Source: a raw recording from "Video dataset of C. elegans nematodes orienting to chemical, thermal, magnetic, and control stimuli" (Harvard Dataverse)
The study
The authors film groups of wild-type adult C. elegans on agar in chemical, thermal or magnetic stimuli, or in matching controls, to compare their migration strategies. The collection holds one movie per assay; the raw movies were made for tracking worm centroids.

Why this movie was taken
It is experiment 10 of the current control for magnetotaxis. The coils carry the same current as for a 0.65 gauss field but antiparallel, giving no net field, only any heat or electrical disturbance. Nominally 20-30 day-1 N2 adults start in a droplet at the centre of a 10 cm agar square and can crawl away only once it is absorbed (time not recorded). Single greyscale view, no fluorescent marker: worms are small bright curves that merge when clumped and may leave or re-enter the view. Only the central ~36 mm is seen (about 56 µm/pixel, inferred). 360 frames, 5 s apart, about 30 min (inferred; no timestamps); body undulations are not resolved. Assay rotation is unknown. Background subtraction dims static features and worms that stay put, and leaves dark halos around clumps. Fixed lines, dots or crosses are taken to be plate features, reflections or pen marks.

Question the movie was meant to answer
How do the worms move and distribute over time when the coils are powered without a net magnetic field, and is there any directional preference?

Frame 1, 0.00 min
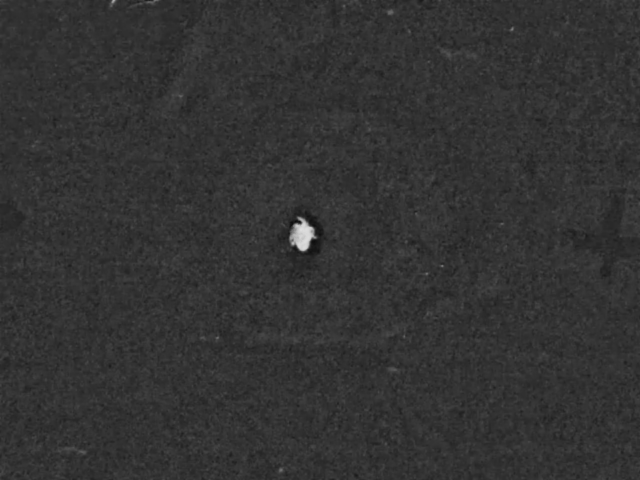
The system is a group of young adult *C. elegans*, each about 1 mm long, confined together at the centre of a bare agar arena. On agar, a worm pushes itself forward with dorsoventral body waves: motor neurons alternately contract opposing body-wall muscles, and surface tension presses the animal against the gel. In other work, worms taken off food first search locally, with frequent reversals and sharp omega turns, then after roughly 15 min shift to longer runs (PMC4358340). Sensory neurons bias these runs and turns when a gradient is present. The AFD neurons have been proposed to contribute to magnetic orientation (PMC4525075), but a blinded replication found no evidence for it (PMC5898909), so the claim is contested. Here the antiparallel coils cancel each other's field, so any consistent heading would have to come from heat, electrical disturbance, plate asymmetries or chance.

At the start the worms have not dispersed. They form one compact mass roughly 1.5 by 2 mm, too tightly packed to count, with no clear worm elsewhere on the agar. Short projections at its edge are probably heads or tails of individual animals. The group is probably still held by the capillary forces of the droplet, in which worms thrash without gaining ground, although the liquid itself cannot be made out. This single frame gives no information on directional preference.

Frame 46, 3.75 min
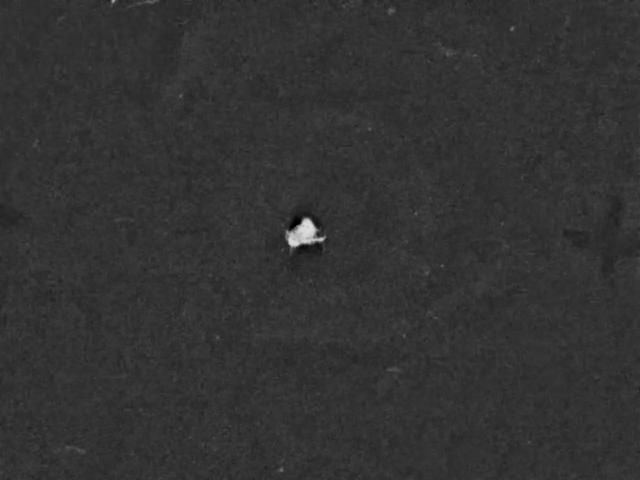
The worms are active but still confined: the mass changes outline repeatedly while its centre stays put, and no animal crawls clear in almost 4 minutes. The group first draws into a smoother, rounder clump, through about 1.8 min. Then worms begin to project from its rim, and by about 3.2 min the mass has loosened, with gaps inside and bodies extending on several sides. By 3.75 min it has packed together again into a broad wedge about 2 mm across, with one body jutting well out on one flank.

The rounding fits surface tension gathering worms in a remnant of liquid. The later projections probably mean that this liquid is thinning, so heads or tails can reach past its edge but whole bodies are pulled back. Social clumping is less likely, because N2 carries the high-activity form of the NPR-1 receptor, which suppresses aggregation in other work. The projections change sides, so they show no directional preference.

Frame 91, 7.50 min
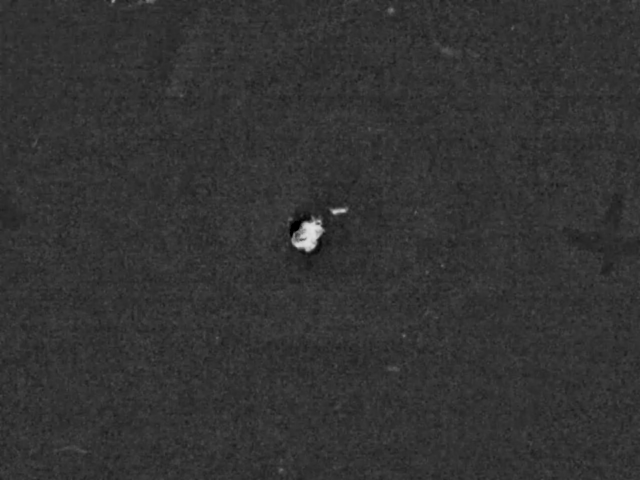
The first worm has broken free, but it is already turning back. A separate body about 1 mm long, the length of a single adult, is clear of the rim by 7.25 min, on the side where a body was projecting at 6.83 min. By 7.33 min it is about 3 mm from the group's centre. By 7.50 min it has come back to less than 1 mm from the rim and lies broadside to the group. Its pace, up to about 0.2 mm/s, is normal for an adult crawling off food, so its body waves already grip the agar.

Escape came after failed attempts. At 5.0 min worms stretched out on opposite sides, some reaching about 1 mm beyond the rim, yet by 6.25 min the group was compact again. This supports capillary tethering: the remaining liquid is probably now thin enough for body-wall muscle thrust to overcome its pull, at least locally. Voluntary reversals could also explain the retreats, and a turn is the likelier cause once a worm is clear of the rim.

The rest stay clumped at the release site, so exit is not synchronous. One departure, perhaps set by where the meniscus was weakest, says nothing about directional preference.

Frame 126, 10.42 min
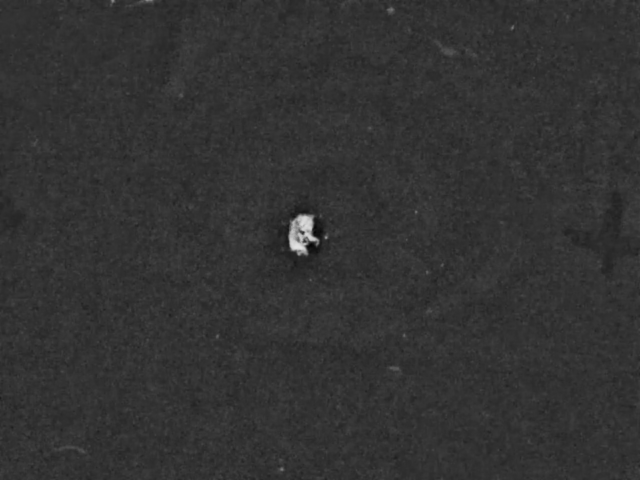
The worms are still held at the release site, and the first escape lasts less than a minute. The free worm curves round the rim, staying within about 1 mm of it, touches the neighbouring flank at 7.92 min and has merged by 8.0 min. Because it crawled round the group before rejoining, it was not simply dragged back the way it came; a turn and a looping path, as in local search, explain this better, although residual liquid may have helped over the last fraction of a millimetre.

Other worms keep probing outward, on that flank and on the opposite side, where one body extends about 1 mm at 9.4 min. By 9.9 min it has been drawn back in. At 10.4 min the group is an open, curved mass about 2 mm long with internal gaps, suggesting looser packing. A residual liquid film may still pull such half-emerged worms back.

By 8.4 min a spot far smaller than a worm also lies beside the flank where the worm rejoined, where bodies had just been reaching out, and it stays put. It could be an egg or debris left by a worm. With no lasting departure and projections on changing sides, there is still no evidence of directional preference.

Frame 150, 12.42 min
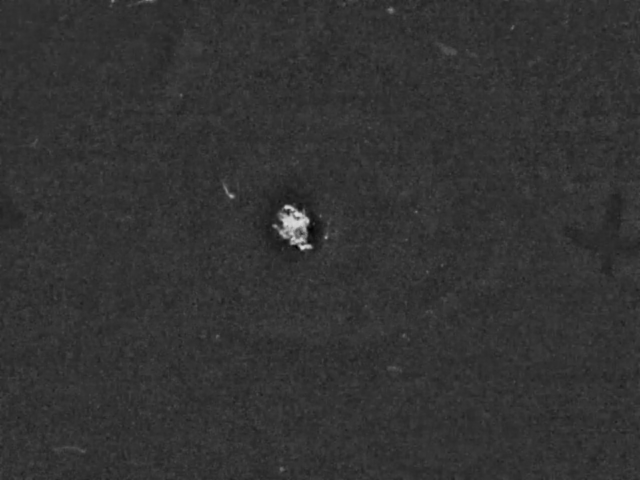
One worm has now clearly left the group and is crawling over open agar at normal speed. By 11.42 min a worm-length body lies just off the clump. Over the next 20 s it curves round the rim, and by 11.75 min it is nearly 3 mm from the group's centre on an adjacent flank. By 12.08 min it has gained roughly another 3 mm in 20 s, about 0.16 mm/s, so its body waves are gripping the gel well.

It then changes course. At 12.08 min its body is short and compact, and by 12.42 min it is extended again, almost 2 mm away and slightly nearer the group. This fits an omega turn, a deep ventral bend common in off-food local search, although a reversal is possible.

The other worms remain clumped, with gaps between bodies and shifting projections, so release is gradual, probably as residual liquid disappears. A single worm whose heading nearly reverses shows no directional preference.

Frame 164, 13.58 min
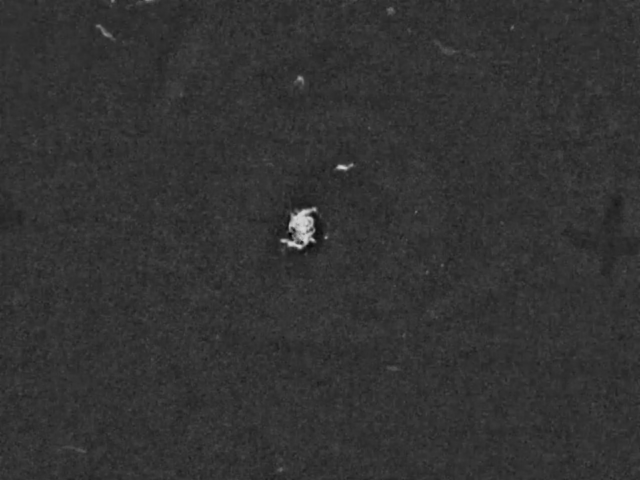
Release has sped up: two more worms pull free, and the first escapee has switched from turning to a long outward run. The change of course at 12.42 min did not lead it back. It has covered about 11 mm in 70 s, ending roughly 15 mm from the group. Its net speed is about 0.16 mm/s but uneven, which suggests sustained forward crawling with brief slowing or small reorientations.

The second worm projects from the rim at 13.0 min and is free by 13.17 min. The third projects from the same flank and is free by 13.42 min. Both quickly reach about 0.25 mm/s, so neither is dragged back. A shared exit suggests a local breach in the liquid, or worms following a track left in the agar.

The third worm then veers aside, while the second bends sharply, possibly starting a turn. The headings fan out but occupy the same half of the arena. Three worms, two sharing an exit, cannot establish a directional preference. The others remain in a loose, looped mass, still extending bodies on opposite flanks.

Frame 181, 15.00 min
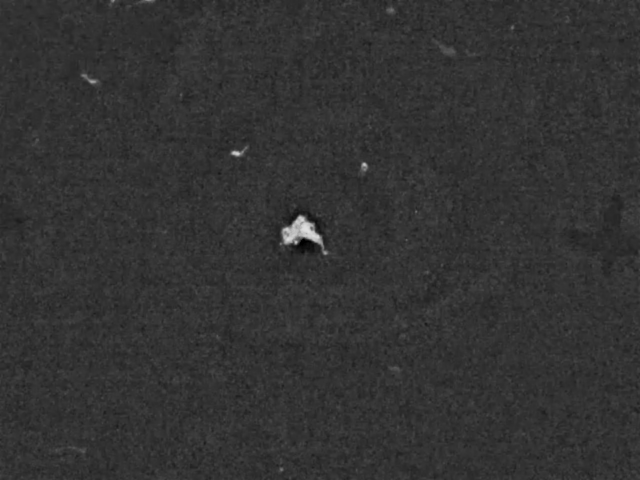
Worms now leave from several flanks, but one of the earlier escapees comes back. The first runs out of view by 14.08 min. The third curves outward and is gone by 14.75 min, probably past the edge. The second turns about and heads for the group, reaching within about 3 mm of its centre by 14.33 min, and has vanished by 14.50 min. It most likely rejoined, so its sharp bend was probably a turn of the kind seen in local search.

A fourth worm peels off another flank by 14.33 min and runs at roughly 0.3 mm/s. By 14.75 min two more free bodies lie on opposite sides of that group, though one may be the returnee leaving again. Exit from different flanks weakens the single-breach or shared-track idea and supports liquid loss around more of the rim.

Free worms still keep to the same half of the arena. With so few, and at least one reversing course, plate asymmetry or chance remains sufficient. The rest stay clumped, one stretching out on the opposite side.

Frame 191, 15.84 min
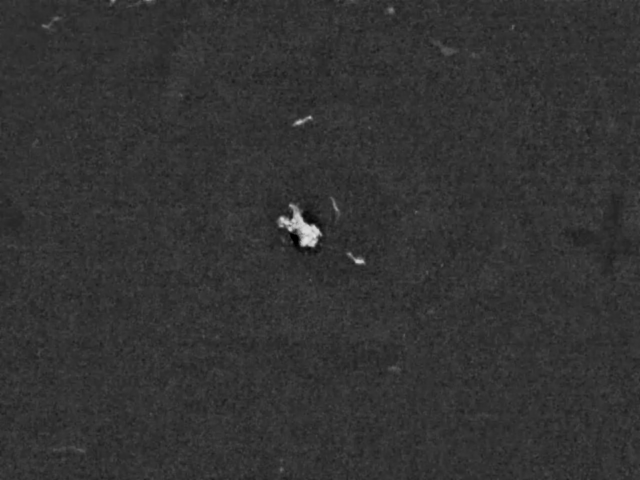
The free worms are now mostly searching locally, and exits have spread to the previously unused side. One worm heads away, curls into a tight ring at 15.42 min, then sets off almost the opposite way, covering nearly 6 mm in 25 s (about 0.23 mm/s). This is strong evidence for an omega turn, in which a deep body bend swings the head back toward the tail. A second keeps changing course within a few millimetres of the group and ends as the faint body beside it at 15.84 min.

A worm stretching from the opposite flank is briefly separate at 15.42 min, touches the group again, then is clear by 15.84 min, over 3 mm from its centre. The rest form a loose, elongated mass with bodies extending on several sides, so release is probably becoming less restricted. The fourth worm is faint near the far edge at 15.17 min and has probably left view by 15.25 min; a body near the same far corner from 15.67 min may be it coming back.

The turns and this new exit weaken the earlier one-sided pattern.

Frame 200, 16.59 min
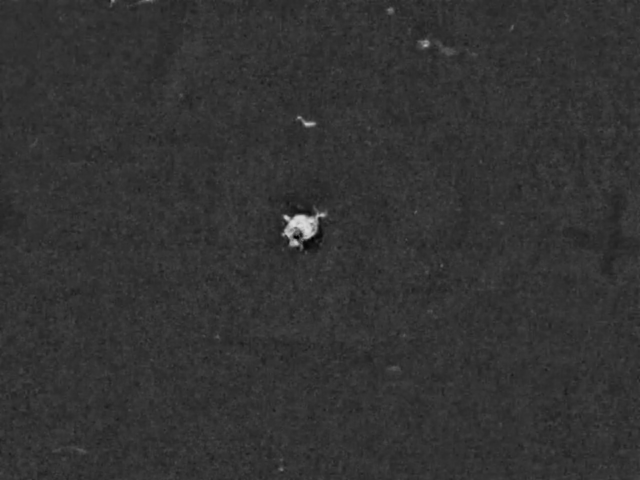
The free worms curve around their release site more than they disperse from it, and one goes back into the group. The faint worm beside the clump skirts the rim at about 0.24 mm/s until 16.17 min, then turns inward. It touches the clump around 16.34 min and has merged by 16.59 min. It was crawling freely, so a search path that looped back probably explains the return better than liquid tethering alone; attraction cannot be excluded.

The worm that left on the previously unused side swings around the group, peaking near 0.3 mm/s, into the half used earlier. Its exit was therefore weaker evidence against one-sidedness than I suggested. A third worm changes course near 16.1 min, then runs outward at about 0.25 mm/s. The body in the far corner is gone by 16.0 min, probably out of view.

The clump loosens around 16.17 min and rounds up again, with no new lasting exit. Both clearly free worms are in the same half, but their changing headings and small number still do not establish a directional preference.

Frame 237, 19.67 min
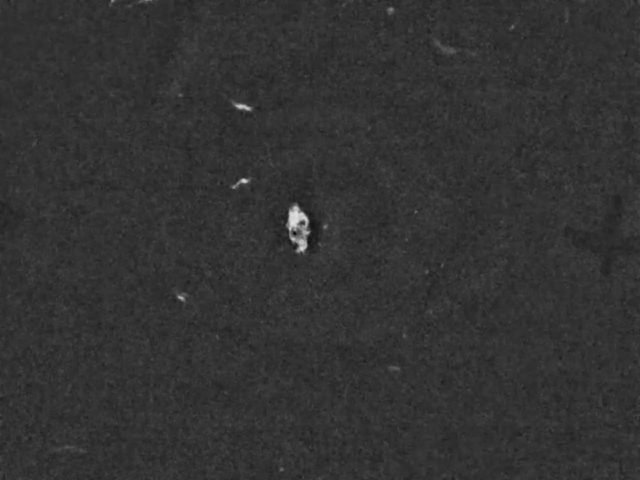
Release continues as a trickle from several flanks, while returns and departures from view keep the number of free worms low, with no more than four in view. Two worms already loose run out of view, one by about 17.8 min and another, after doubling back across the arena, by 18.17 min. A new worm stretches from the previously little-used flank, is free by 17.0 min and reaches nearly 6 mm from the group by 17.59 min, then curves back to about 3 mm by 18.17 min. Outward crawling is therefore still interrupted by turns, as in off-food local search.

At 18.17 min the mass stretches into a band about 4 mm across, and the nearest free worm on another flank is gone, most likely having rejoined. By 18.67 min three worms are free near the group, so exit and re-entry both continue. A worm about 15 mm out at 19.17 min had appeared near the edge about 10 s before, so it had most likely wandered back in; it has left again by 19.6 min.

The remaining group is elongated, with internal gaps, consistent with weaker liquid confinement. All three free worms end on one side, adjacent to the earlier favoured one. This shifting bias fits exploratory turning and chance better than a fixed heading, although most excursions still go to the same half of the arena.

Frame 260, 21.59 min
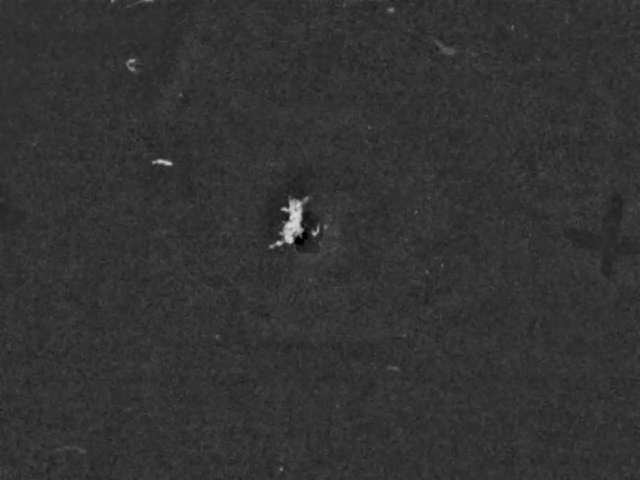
The worms stay mixed between exploratory runs and local searching, and no new worm makes a lasting exit from the mass. The farthest free worm ran outward at about 0.2 mm/s until 20.67 min, then curved and probably left view near 21.25 min. The other two looped around one flank, one passing within about 2.5 mm of the group's centre at 20.34 min. They came within about 1.5 mm of each other at 20.92 min, then one sped away while the other lingered, so neither looks attracted to its neighbour. The U-shaped body of the outer worm at 21.59 min fits a turn.

The clump splays bodies outward at 20.67 min, tightens by 20.92 min, then stretches again. By 21.59 min one bent worm lies just off the opposite flank, but earlier detachments like this were reversed. Residual liquid or reversals could both explain these retreats. The free worms' shared half is suggestive, yet their looping paths and small number show no reliable heading.

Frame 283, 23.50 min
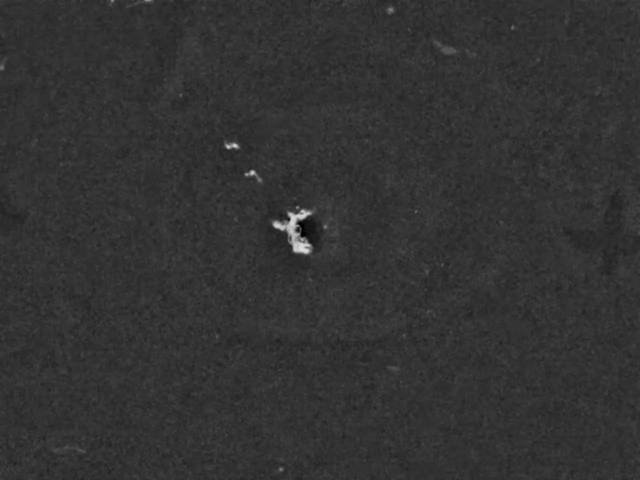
Individual worms now leave readily, but exploratory turns still bring some back. The bent worm off the opposite flank does get clear: a free body, most likely the same animal, is nearly 3 mm from the group's centre at 21.92 min, then curves round that side and has most likely rejoined by 22.67 min. A free-crawling loop fits local search better than capillary pull.

Another worm stretches out at 22.25 min, is free by 22.50 min, and crawls at about 0.15 mm/s before slowing sharply with a bent body at 23.17 min, probably reorienting. By 23.50 min two worms share that area; the second left the mass within the last 10 s.

The inner of the earlier pair runs off at 0.2 mm/s and leaves view. The outer one also goes out, by 22.1 min. A worm, perhaps the same one, comes in over that edge at 22.50 min, runs along it for about 4 mm, curls tightly at 22.84 min and is out of view again by 23.0 min.

The mass opens into loops and branches, so contact is loosening. Free worms again end in the commonly used half, but the exit and return opposite keep this a weak bias.

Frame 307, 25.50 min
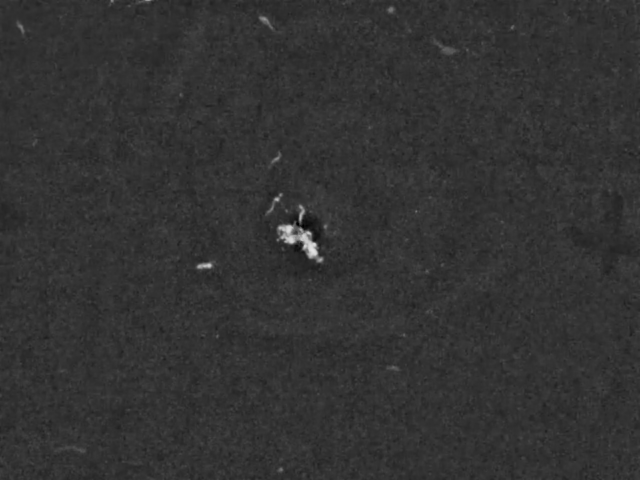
More worms are now loose at once than at any earlier point, though returns still offset exits. Five are separate at 25.50 min: two recent leavers within about 5 mm of the group, one lingering on an adjacent flank, and two near the edge of view. A sixth body stretches from, or lies just off, the rim.

The edge worms are repeat visitors. Around 23.5–23.9 min two come in over different stretches of the commonly used side. One loops for about 30 s and is out again by 24.3 min; the other slows, turns and leaves by 24.84 min. Near 25.0 min two worms, perhaps the same pair, come in again. One near worm turns back and has most likely rejoined by 24.50 min. The flank worm runs at about 0.26 mm/s, then doubles back and nearly stops with a shortened body. All this fits search turns interrupting runs, now far from the group as well as beside it.

The mass splays into branches, so confinement is weak. Every free worm stays in the commonly used half. That bias is now harder to dismiss, but repeat visits by the same animals inflate it, and their headings vary. A plate asymmetry or chance could explain it.

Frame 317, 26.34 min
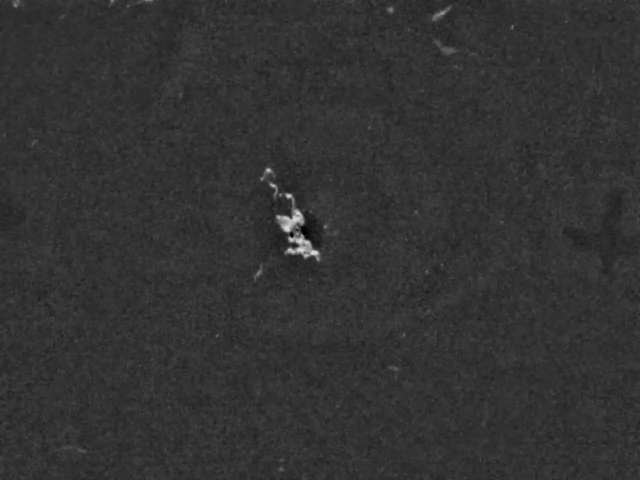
Long outward runs and looping local search now go on side by side, and the mass keeps both releasing and regaining animals. One recent leaver runs about 12 mm farther out in 50 s, near 0.25 mm/s overall. It slows with a shortened body around 26.17 min, then speeds up on a new course, a brief reorientation within a run. The flank worm resumes crawling at about 0.3 mm/s, swings roughly 7 mm from the group, bends compactly near 25.92 min and curves back to within 3.5 mm, so its stall did not mark exhaustion.

The nearest worm has most likely rejoined by 25.92 min. Another body lies just off the opposite end at 25.92 min but is gone by 26.09 min, probably back too. The two edge worms have left view.

By 26.34 min two bodies trail out in file beyond a third that still stretches from the mass, suggesting a shared exit or track-following. The flank worm's loop through the side opposite this file weakens the one-sidedness I stressed at 25.50 min.

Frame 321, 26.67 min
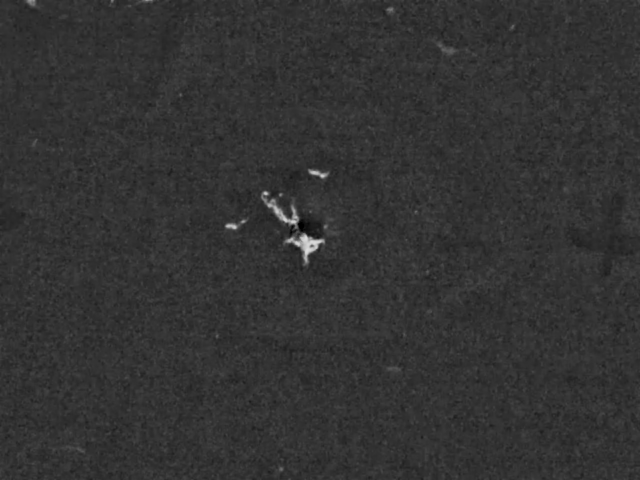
The clump is pulling apart into two groups, a sign that whatever held it as one body is now weak. By 26.50 min only a narrow bridge of bodies joins a lobe on the exit flank to a denser one opposite. By 26.67 min the first is drawn into a strand over 2 mm long, and the second splays into a star. A single droplet would tend to round the worms up, so the liquid has probably thinned or broken into patches.

The far runner leaves view by 26.50 min. The leading worm of the file speeds up from about 0.1 to 0.25 mm/s but arcs around the group, about 3 mm out. The second worm probably veers sideways at nearly 0.4 mm/s, shortens at 26.59 min, then heads partway back, fitting a turn or reversal. It could instead be the flank worm, which otherwise rejoined. The third stays attached.

This divergence weakens the track-following idea at 26.34 min, and no common heading emerges.

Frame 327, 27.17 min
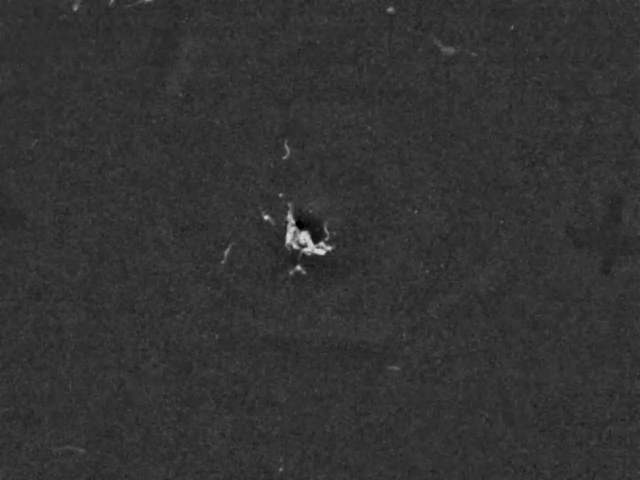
The group has not split for good: by 26.92 min the two lobes have merged into one elongated mass, so the separation at 26.67 min was transient. Even so, bodies now come off nearly every side, which suggests that the remaining liquid holds them only weakly.

Turning governs what happens next. The file's former leader curls into a ring at 26.75 min, fitting an omega turn, lingers, then heads back and has probably reached the group by 27.17 min. Two other worms leave, shorten about 3 mm out near 26.92 min, then resume crawling at roughly 0.2 mm/s: one continues outward, while the other veers to skirt the group. A worm on the opposite flank is free by 27.00 min, bends compactly at 27.09 min, and is almost back at the rim, V-shaped, by 27.17 min.

Such frequent reorientation right after exit fits local search better than simple tethering, although crowding or contact could also trigger turns. Exits in several directions again give no common heading.

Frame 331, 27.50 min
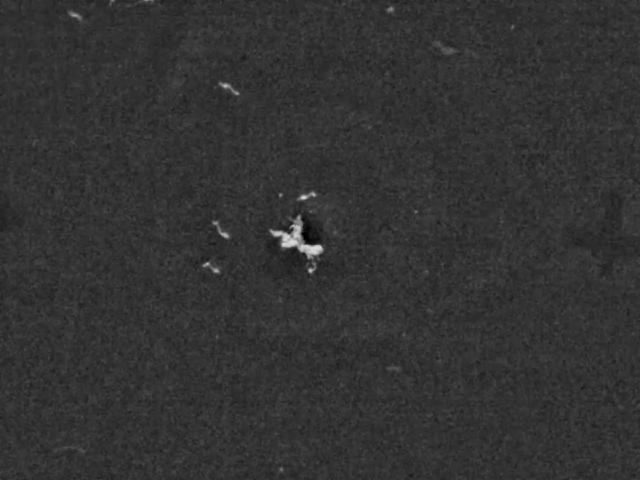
Most of the free worms are now in forward crawling, but paths near the group still bend or loop back. The outward-going worm keeps about 0.25 mm/s for 20 s along a curved course, ending nearly 10 mm from the group, as expected when forward drive outlasts reversals and sharp turns. Another, which hesitated beside the mass with a curved body until about 27.34 min, most likely then skirts its rim at about 0.3 mm/s.

The V-shaped worm stays near the rim only briefly; it appears to leave along the neighbouring flank by 27.25 min. There two worms come within 1 mm at 27.34 min, then part to about 2 mm, so contact again brings no clumping. A worm freed opposite by 27.34 min stalls and curls into a loop back at the rim by 27.50 min, fitting a turn, although residual liquid could also pull it back.

A body near the far corner is probably re-entering the view. The mass remains branched but connected. Free worms again favour one half, but their divergent headings argue against a shared cue.

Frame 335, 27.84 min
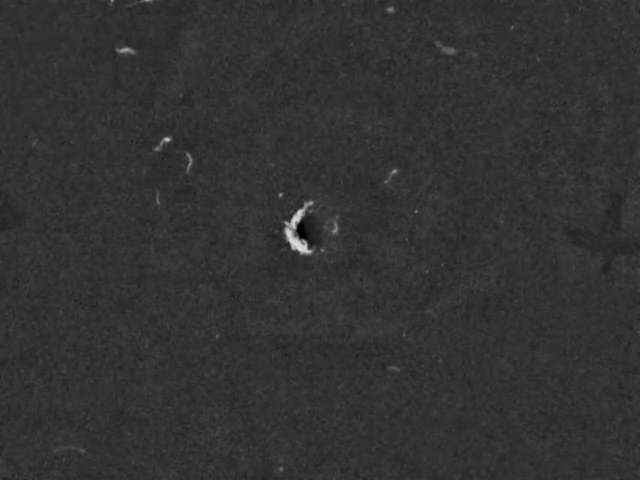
Steering, rather than tethering, now shapes dispersal, as free worms change course without losing speed. The outward runner bends its body compactly at 27.59 min and turns by roughly 80°, a sharp turn but not a reversal. It then crawls across the others' side at about 0.24 mm/s, staying 9–10 mm from the group, so its outward progress stops although its drive does not. Two neighbouring worms travel outward at 0.2–0.25 mm/s on roughly parallel tracks, and one comes within 2 mm of the runner on a crossing course. The far-corner worm has indeed re-entered and comes inward, slowing briefly.

A worm beside the rim leaves toward the opposite side at nearly 0.3 mm/s, then veers sharply about 6 mm out. The looped worm has most likely rejoined.

The clump opens into a crescent about 3 mm long, perhaps lining the margin of residual liquid, though body contact could also shape it. A faint curved body near its open side may be a new exit. The crossing headings still show no common direction.

